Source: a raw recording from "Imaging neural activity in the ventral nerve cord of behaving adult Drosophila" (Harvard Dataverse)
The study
The authors open the dorsal thorax of adult flies to image the nerve cord and neck connective by two-photon microscopy while the animal moves its legs on a ball. MDNs, brain-to-nerve-cord neurons, were known from artificial activation experiments; their natural activity during behaviour was not.

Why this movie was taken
It is one whole trial of many, collected to relate MDN activity to spontaneous behaviour; it was not chosen as an example. Tethered adult female, MDN > GCaMP6s, tdTomato. Left: x-z cross-section of the neck connective, 0.123 µm/px horizontally; vertical is depth (scale unknown, spots elongated by the optics). Cyan: GCaMP6s (calcium); red: tdTomato (activity-independent); white: both. Shared shifts or changes suggest tissue motion, which is uncorrected. Spots are not individually identified; the fly's left/right is unrecorded. Each image averages 2 scans, smoothed, with fixed contrast. Right: infrared side view, one snapshot per frame, so steps and walking direction are unresolved; yellow tint marks pixels that moved during that frame; black where video is missing. 300 frames, 0.821 s apart, 0-245.4 s. One air puff onset is recorded at 27.0 s. No control group.

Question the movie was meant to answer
Does calcium in these axons change during the trial, and is any change related to the fly's movements?

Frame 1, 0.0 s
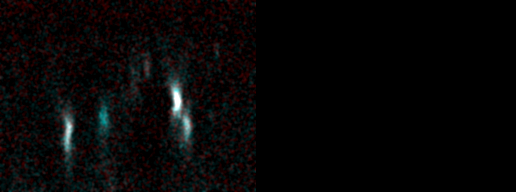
Moonwalker descending neurons carry commands from the brain through the neck to the leg circuits of the nerve cord. Earlier work describes two per brain hemisphere, and shows that artificially activating them makes flies walk backward. When such a neuron fires, calcium enters through voltage-gated channels and GCaMP6s brightens. This sensor rises and decays over roughly a second or more, so it reports bouts of firing rather than single spikes. tdTomato does not respond to calcium, so a GCaMP6s rise without a matching tdTomato rise is the signature to look for. The trial asks whether such rises occur naturally, and whether they accompany leg movements or the later air puff.

The connective is cut across here, so each axon appears as a spot. Four clear profiles, two on each side of the middle, fit the expected four axons, although none is identified; the fainter profiles between them may be other labelled fibres. Three carry both markers, while one inner profile shows mostly GCaMP6s. That difference could reflect unequal expression as easily as higher calcium, and one moment cannot separate them. Calcium is therefore only a starting reference, and with no side-view video yet, whether the fly is resting or moving is unknown.

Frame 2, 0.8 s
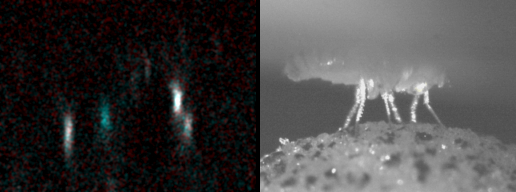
The fly is standing, so this interval gives a first look at the axons in a nearly still animal. All six legs reach the ball and carry no sign of movement; only a faint motion trace appears near the base of what are probably the front legs. Holding a posture still takes steady motor neuron output and feedback from leg sensors, so a quiet fly does not mean a silent nerve cord.

In the outer axon on one side and the deeper axon of the pair on the other, GCaMP6s looks slightly weaker relative to tdTomato. That could be calcium being pumped out after earlier firing, but a single dim step is no larger than scan noise or a small shift of the tissue might produce, so I would not call it a change in activity. The inner axon remains mostly GCaMP6s while the fly stands, which makes a lasting expression difference somewhat more likely than a brief burst, though steady firing is still possible.

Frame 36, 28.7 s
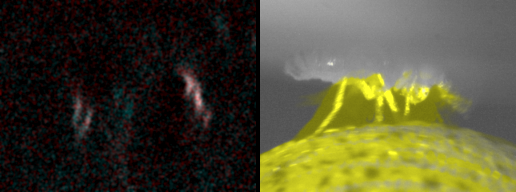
The axons' calcium fell while the fly stood, then rose briefly as the air puff set the animal moving. By 4-6 s GCaMP6s relative to tdTomato had dropped by more than half in the three double-labelled axons while tdTomato persisted, so the weakening I dismissed at 0.8 s was probably the start of a real decline. Pumps were probably clearing calcium from earlier firing, though the start of scanning could itself have roused these cells. A partial rise near 13-16 s argues against bleaching alone; small movements, perhaps of the mouthparts, accompanied it but also occurred without it. The inner axon keeps its GCaMP6s bias, favouring an expression difference.

At 27.9 s, just after the puff, GCaMP6s is up by about half relative to tdTomato in both outer axons, with tdTomato steady and the axons not yet displaced, so this small, shared rise is probably renewed firing. The deeper neighbour barely joins it. MDNs are known to receive mechanosensory input (PMC7710706), so the puff may have reached them directly, or the start of movement may have. Now the legs and ball move vigorously, and a shifting nerve cord doubles one profile and dims both markers, so this moment alone is a poorer guide.

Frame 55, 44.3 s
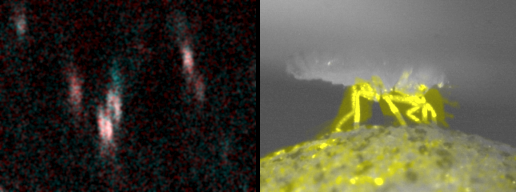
The fly keeps moving its legs for more than 15 s after the puff, yet calcium in the double-labelled axons does not stay raised. GCaMP6s is back to its earlier level relative to tdTomato within about 4 s and is lowest at 38-42 s, so the small rise at the puff was not sustained. These axons apparently need not fire strongly for the legs to move; nerve cord circuits and other descending neurons could sustain stepping, although walking direction is unresolved.

Now the legs at the probable head end are folded, perhaps for grooming. A bright profile appears beside the inner axon, carrying both markers, and another near the edge of the section. Firing cannot raise tdTomato, so a shift of the connective probably brought other labelled fibres into the plane. Both outer axons have regained a little GCaMP6s relative to tdTomato since 42 s, though tdTomato still dominates them; with this displacement, a calcium rise is possible but unproven.

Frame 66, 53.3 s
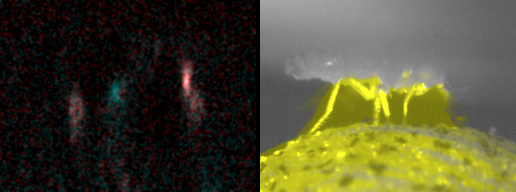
Calcium rises and falls together in both outer axons, the clearest sign so far of a natural firing bout, and the fly briefly stops near its peak. GCaMP6s gains on tdTomato on both sides at 46.0-46.8 s, roughly doubles in ratio by 48.4 s, with the deeper neighbour joining, and is weak again by 51.7 s, leaving mainly tdTomato now. Both markers shift as the tissue moves, but displacement alone poorly explains a matched change in their ratio on both sides, while the deeper central profile stays more evenly labelled or tdTomato-rich. Shared brain input or coupling between the cells could make them rise together; firing then stopped and pumps cleared calcium.

Legs and ball move before the rise, the ball almost halts at 48.4 s, and vigorous movement is back by 49.3 s. Calcium was already climbing about 1.6 s before the halt, so the bout may accompany a break in walking, such as a stop or a switch of manoeuvre, rather than movement as such. One event cannot show this, and direction is unresolved. The inner axon remains mostly GCaMP6s, still without a clear bout of its own.

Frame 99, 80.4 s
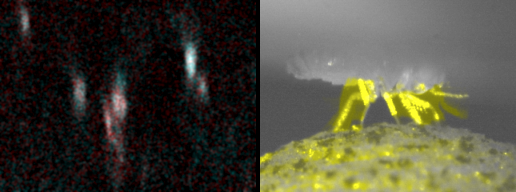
The outer axons begin a second shared firing bout, just after a brief halt that ends more than 20 s of movement with little sign of activity. From 53.3 to 77.2 s the legs and ball keep moving, often vigorously, and the outer axons stay mostly tdTomato-rich; one gains GCaMP6s for a single moment at 55.8 s without its counterpart. At 78.0 s the ball nearly stops while calcium is still low. By 79.6 s GCaMP6s matches tdTomato on both sides and in the deeper neighbour, and it remains high now, strongest in one outer axon. The connective had shifted similarly at 62.4 s, bringing the same extra profiles into the plane without this ratio change, so displacement alone is a poor explanation. The central profile remains mixed or tdTomato-rich, which argues against a general brightening of GCaMP6s.

The legs at the probable head end now reach off the ball. Similar reaching at 62.4 and 67.3 s came without raised calcium, so reaching itself does not explain the bout. A second bout beside a halt strengthens the possible link to interrupted walking, but here the halt comes first, so the firing may follow the stop or accompany the next manoeuvre rather than cause the stop.

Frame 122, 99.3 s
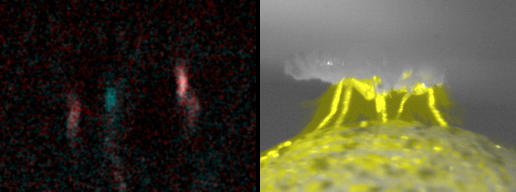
The second firing bout holds for about 6 s, then ends over roughly 3 s, and the outer axons are left with little calcium. GCaMP6s stays about level with tdTomato on both sides until 85.4 s, weakens at 86.2 s, first on the side that had been dimmer, and on the other by 87.8 s; by 90.3 s mainly tdTomato remains on both. Firing therefore probably continued through most of the bout and then stopped, leaving pumps and the slow sensor to set the decline.

The ball nearly halts again at 81.3 s, during high calcium, and at 92.8 s, when calcium is at its lowest. That second halt shows that stopping does not by itself bring on these bouts. As movement resumes, both outer axons regain a little GCaMP6s, one at 96.1 s and the other at 96.9 s, and lose it again by now despite strong movement. The change is small but shared, so it may be a weak burst of firing.

The deeper central profile leaves the plane at 87.0 s and now, probably because the connective shifts. The inner axon stays GCaMP6s-rich, consistent with an expression difference.

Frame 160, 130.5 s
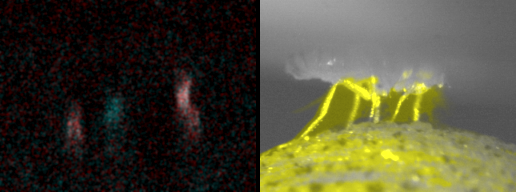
The outer axons fire a third bout, brief and shared across the two sides, while the fly keeps moving. At 103.4 s the ball almost stops with the axons tdTomato-rich, another halt without raised calcium. Between 107.6 and 113.3 s both outer axons gain a little GCaMP6s, too little for a clear bout. From 117.4 s the ratio climbs on both sides and peaks at 119-120 s, with GCaMP6s matching or exceeding tdTomato and a weaker rise in the deeper neighbour. It is mostly gone by 123.1 s, and tdTomato dominates at 125.6 s. The fall within about 4 s suggests that firing stopped and calcium was cleared, and a repeated pairing strengthens the case for shared input or coupling.

Tissue motion doubles the profiles near the peak, but similar doubling at 114.9 s came without this matched ratio change. The inner axon does not brighten with them, arguing against a general gain in GCaMP6s signal.

The legs and ball move before, during and after the bout, without a halt like those near 48 and 78 s. A pause is therefore neither necessary nor sufficient for these axons to fire; a link to direction or a particular manoeuvre remains a guess. Now they hold little calcium despite continued leg movement.

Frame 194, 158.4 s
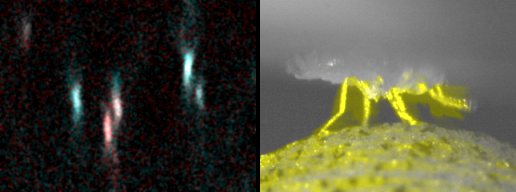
The outer axons enter their strongest and longest bout so far, beginning about 6 s before the fly stops and continuing through the pause. One outer axon gains GCaMP6s first, at 135.5-137.1 s, while its counterpart stays tdTomato-rich; at 137.9 s both rise sharply together while legs and ball move vigorously. As the fly comes to a stand at 143.7 s calcium steps up again, and GCaMP6s strongly dominates in both outer axons and the deeper neighbour for the whole 144.5-152.7 s standstill. It remains high, and in one axon peaks, as movement resumes at 153.5 s, and is still high now with front legs lifted. About 20 s far outlasts this sensor's decay, so firing probably continued or recurred. The signal in one outer axon reaches the top of the display range, so its true peak is hidden.

Leg movement is therefore not needed to keep calcium high, but standing alone does not raise it, since calcium fell during the early rest. A rise that precedes the stop and outlasts it could prepare a halt or a change of manoeuvre; that is a guess. The central profile stays tdTomato-rich, arguing against general brightening; it now lies against the inner axon, which shows no matching rise.

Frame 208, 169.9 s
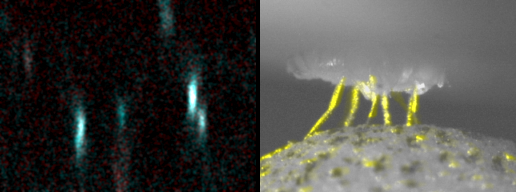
The outer axons end their long bout while the legs work hard, then fire again as the fly comes to a brief stop. GCaMP6s draws level with tdTomato by 160.0 s and falls below it on both sides by 162.5 s, so firing probably stopped and calcium was cleared within a few seconds. Calcium stays fairly low through vigorous leg movement until 166.7 s. At 167.5-169.1 s it rises in both outer axons while the legs and ball are still moving, first a little ahead in the one beside the deeper neighbour. Now, at the near-stop, GCaMP6s strongly dominates in both and in the deeper neighbour, a rise fast enough to suggest a strong, shared burst of input.

The legs now stand on an almost still ball. As in the long bout, calcium began to climb before the stop, here by about 2 s, so standing still cannot be what started the firing. In other work MDNs excite a neuron, Pair1, whose activation arrests forward walking (PMC8298091), so a stop could follow from MDN firing, although halts at 92.8 and 103.4 s came with low calcium. A switch between manoeuvres could also explain it. The inner axon stays dim and GCaMP6s-rich, without a matching rise.

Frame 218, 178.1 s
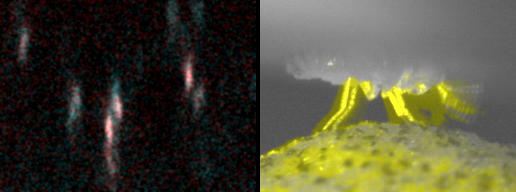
The outer axons fire most strongly as the fly goes from near-standing to vigorous movement, then fall quiet while it is still moving. The stop lasts under 2 s; by 171.6 s the legs and ball are moving strongly, and the GCaMP6s to tdTomato ratio reaches its height in both outer axons and the deeper neighbour only then, at 171.6-172.4 s. It is still high at 174.9 s, so firing probably continued into the new movement rather than calcium lingering from one burst. tdTomato regains ground from 175.7 s. Now the outer axon beside the deeper neighbour is tdTomato-rich, while its counterpart is dimmer but more evenly labelled, so calcium may be clearing unequally after a shared bout; the counterpart also started from a higher ratio, which would make it look slower.

This bout begins just before a brief stop and peaks just after it. That fits input tied to the change between one bout of movement and the next better than input that only holds the fly still, but walking direction is unresolved. The central profile stays tdTomato-rich and now brightens beside the inner axon, probably because the connective shifted.

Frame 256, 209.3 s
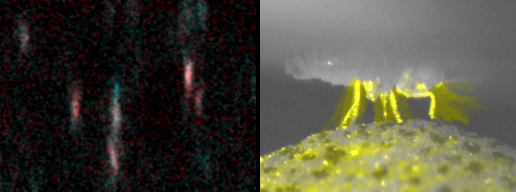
The outer axons finish clearing calcium and then show only one weak, shared rise, although the fly keeps working its legs for about 30 s. By 183.0 s tdTomato dominates both outer axons and the deeper neighbour, including the axon still evenly labelled at 178.1 s, so the imbalance there was one of timing or size after a shared bout. They remain tdTomato-rich through almost all of the interval and now, during vigorous leg and ball movement. Other descending neurons and nerve cord circuits probably sustain this stepping with little MDN drive.

At 192.1-192.9 s both outer axons gain GCaMP6s relative to tdTomato, more strongly in the one beside the deeper neighbour, and the gain has gone by about 197 s. Its size is like the small rise after the puff, so a weak burst of firing is likely, well short of the main bouts. The ball nearly stops at 197.9 s with calcium low, another halt without a bout. The profile against the inner axon brightens in both markers from 193.7 s, as expected from movement of the connective rather than firing. The inner axon keeps its GCaMP6s bias.

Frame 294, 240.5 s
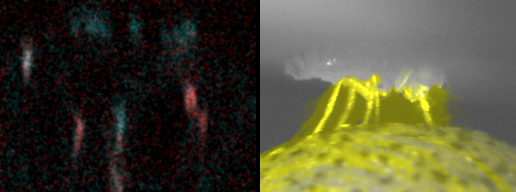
The outer axons fire another long shared bout that begins after a brief halt and spans a full standstill, then fall quiet as the fly moves vigorously. At 211.8-212.6 s the ball nearly stops with calcium still low. As movement resumes calcium climbs, and by 214.3 s GCaMP6s dominates both outer axons, about 1.6 s before the fly stands still at 215.9 s. It stays high through the standstill and rises further in one outer axon from 220.8 to 223.3 s, while the legs and ball are still or only starting to move; the deeper neighbour joins most clearly then. About 12 s at this level suggests firing continued or recurred. By 229.8 s GCaMP6s is fading, faster in the outer axon without the deeper neighbour, and from 234 s tdTomato dominates both.

Five of the six bouts now include a stop or near-stop, and calcium usually climbs before the stand or rises again around restart. Halts at 92.8, 103.4 and 197.9 s and the early rest had low calcium, so stillness is not sufficient; preparing a change of manoeuvre is a guess. Diffuse GCaMP6s-rich profiles nearer the top of the section outlast the bout, and the inner axon shows no matching rise.

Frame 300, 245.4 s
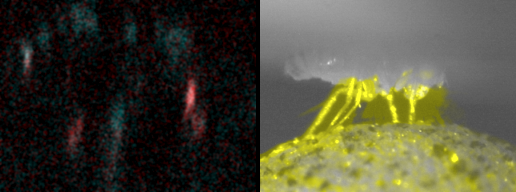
The outer axons and their deeper neighbour stay quiet through the last 5 s while the fly moves vigorously. The legs take up new positions in every snapshot and the ball keeps moving, yet all three profiles remain tdTomato-rich throughout. Sampling here is continuous and GCaMP6s decays slowly, so a strong shared bout would be hard to miss. MDN firing was probably low, with other descending neurons and nerve cord circuits driving the legs.

The profile beneath the inner axon brightens in both markers at 242.9 and 244.6 s and then fades, as a moving connective would produce. The inner axon keeps its GCaMP6s bias.

Over the trial, calcium in the outer axons does change, in repeated shared bouts driven by common input, coupling between the cells, or both. Movement often continues without them. Five of six bouts include a stop or near-stop, but three other halts do not, so they may relate to switching manoeuvres rather than to stillness. Whether they accompany backward walking cannot be judged without walking direction. The single puff was followed by a small rise lasting only a few seconds.

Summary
Moonwalker descending neurons carry brain commands to leg circuits in the nerve cord. Their firing admits calcium, which brightens GCaMP6s but not tdTomato, so a rise in the ratio between them suggests activity. Calcium in the double-labelled axons fell by more than half within about 4 s while the fly stood; three other trials in the dataset also begin high and fall, so starting the scan may itself rouse these cells. The 27.0 s puff was followed by a small, shared calcium rise, gone in about 4 s, while vigorous movement continued. The two outer axons then showed six shared bouts: near 46-51 s, 79-87 s, 118-122 s, 137-161 s, 168-179 s and 214-230 s, with a deeper neighbour joining. Some lasted longer than the sensor's decay, suggesting continued or repeated firing, and afterward pumps probably cleared the calcium. Weaker shared rises came near 96, 108-113 and 192 s. Between bouts, and from 234 s to the end, the axons stayed tdTomato-rich during vigorous movement, so other descending neurons and nerve cord circuits probably sustained it. The inner axon stayed GCaMP6s-rich without a bout, so it may not be an MDN.

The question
The movie answers this partly. Calcium does change: both outer axons gain GCaMP6s relative to tdTomato about two- to fivefold in the six bouts, and the inner axon's GCaMP6s does not change with them. Displacement alone poorly explains matched, repeated ratio changes, although uncorrected motion and a display ceiling make their size uncertain. The relation to movement is weaker. Legs often move with low calcium (183.0, 245.4 s), and calcium stays high while the fly stands (144.5-152.7, 215.9-223.3 s). Five of six bouts include a stop or near-stop, also at 48.4, 78.0, 81.3 and 169.9 s; the bout near 120 s has none, and halts at 92.8, 103.4 and 197.9 s and the early rest had low calcium. Counted as separate events, halts and bouts do not clearly coincide beyond chance. One other trial also had higher ratios in pauses; two more showed no clear difference. Backward walking cannot be tested without direction, and one puff settles little.

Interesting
1. The outer axons rise together across the midline, as paired profiles also do in the three other trials examined. Common brain input could do this; so could gap junctions, which a recent preprint reports synchronise the four MDNs (PMC13001486). I am confident in the pairing, not its cause. Recording the cells with the gap junctions removed, and separately with candidate inputs silenced, would test both.

2. In four bouts calcium began to climb before a halt (46.8, 137.9, 167.5, 214.3 s), and in two it peaked on or near restart (153.5, 172 s). MDNs are known to drive Pair1, which arrests forward walking in adults (PMC8298091), so MDN firing might stop forward walking before a change of manoeuvre. My confidence is low to moderate, because three halts lacked a bout and one bout lacked a halt. Ball tracking and high-speed video over many trials could align bouts to stops and reversals; brief optogenetic silencing during bouts could test need.

3. The outer axons sometimes lose calcium unequally (178.1, 229.8 s). Unequal firing might bias turning, but differing expression, starting level, calcium clearance or focus could explain it. My confidence is low. Comparing left-right ratios with turning, and repeating with activity-insensitive GFP in place of GCaMP6s, would separate these.

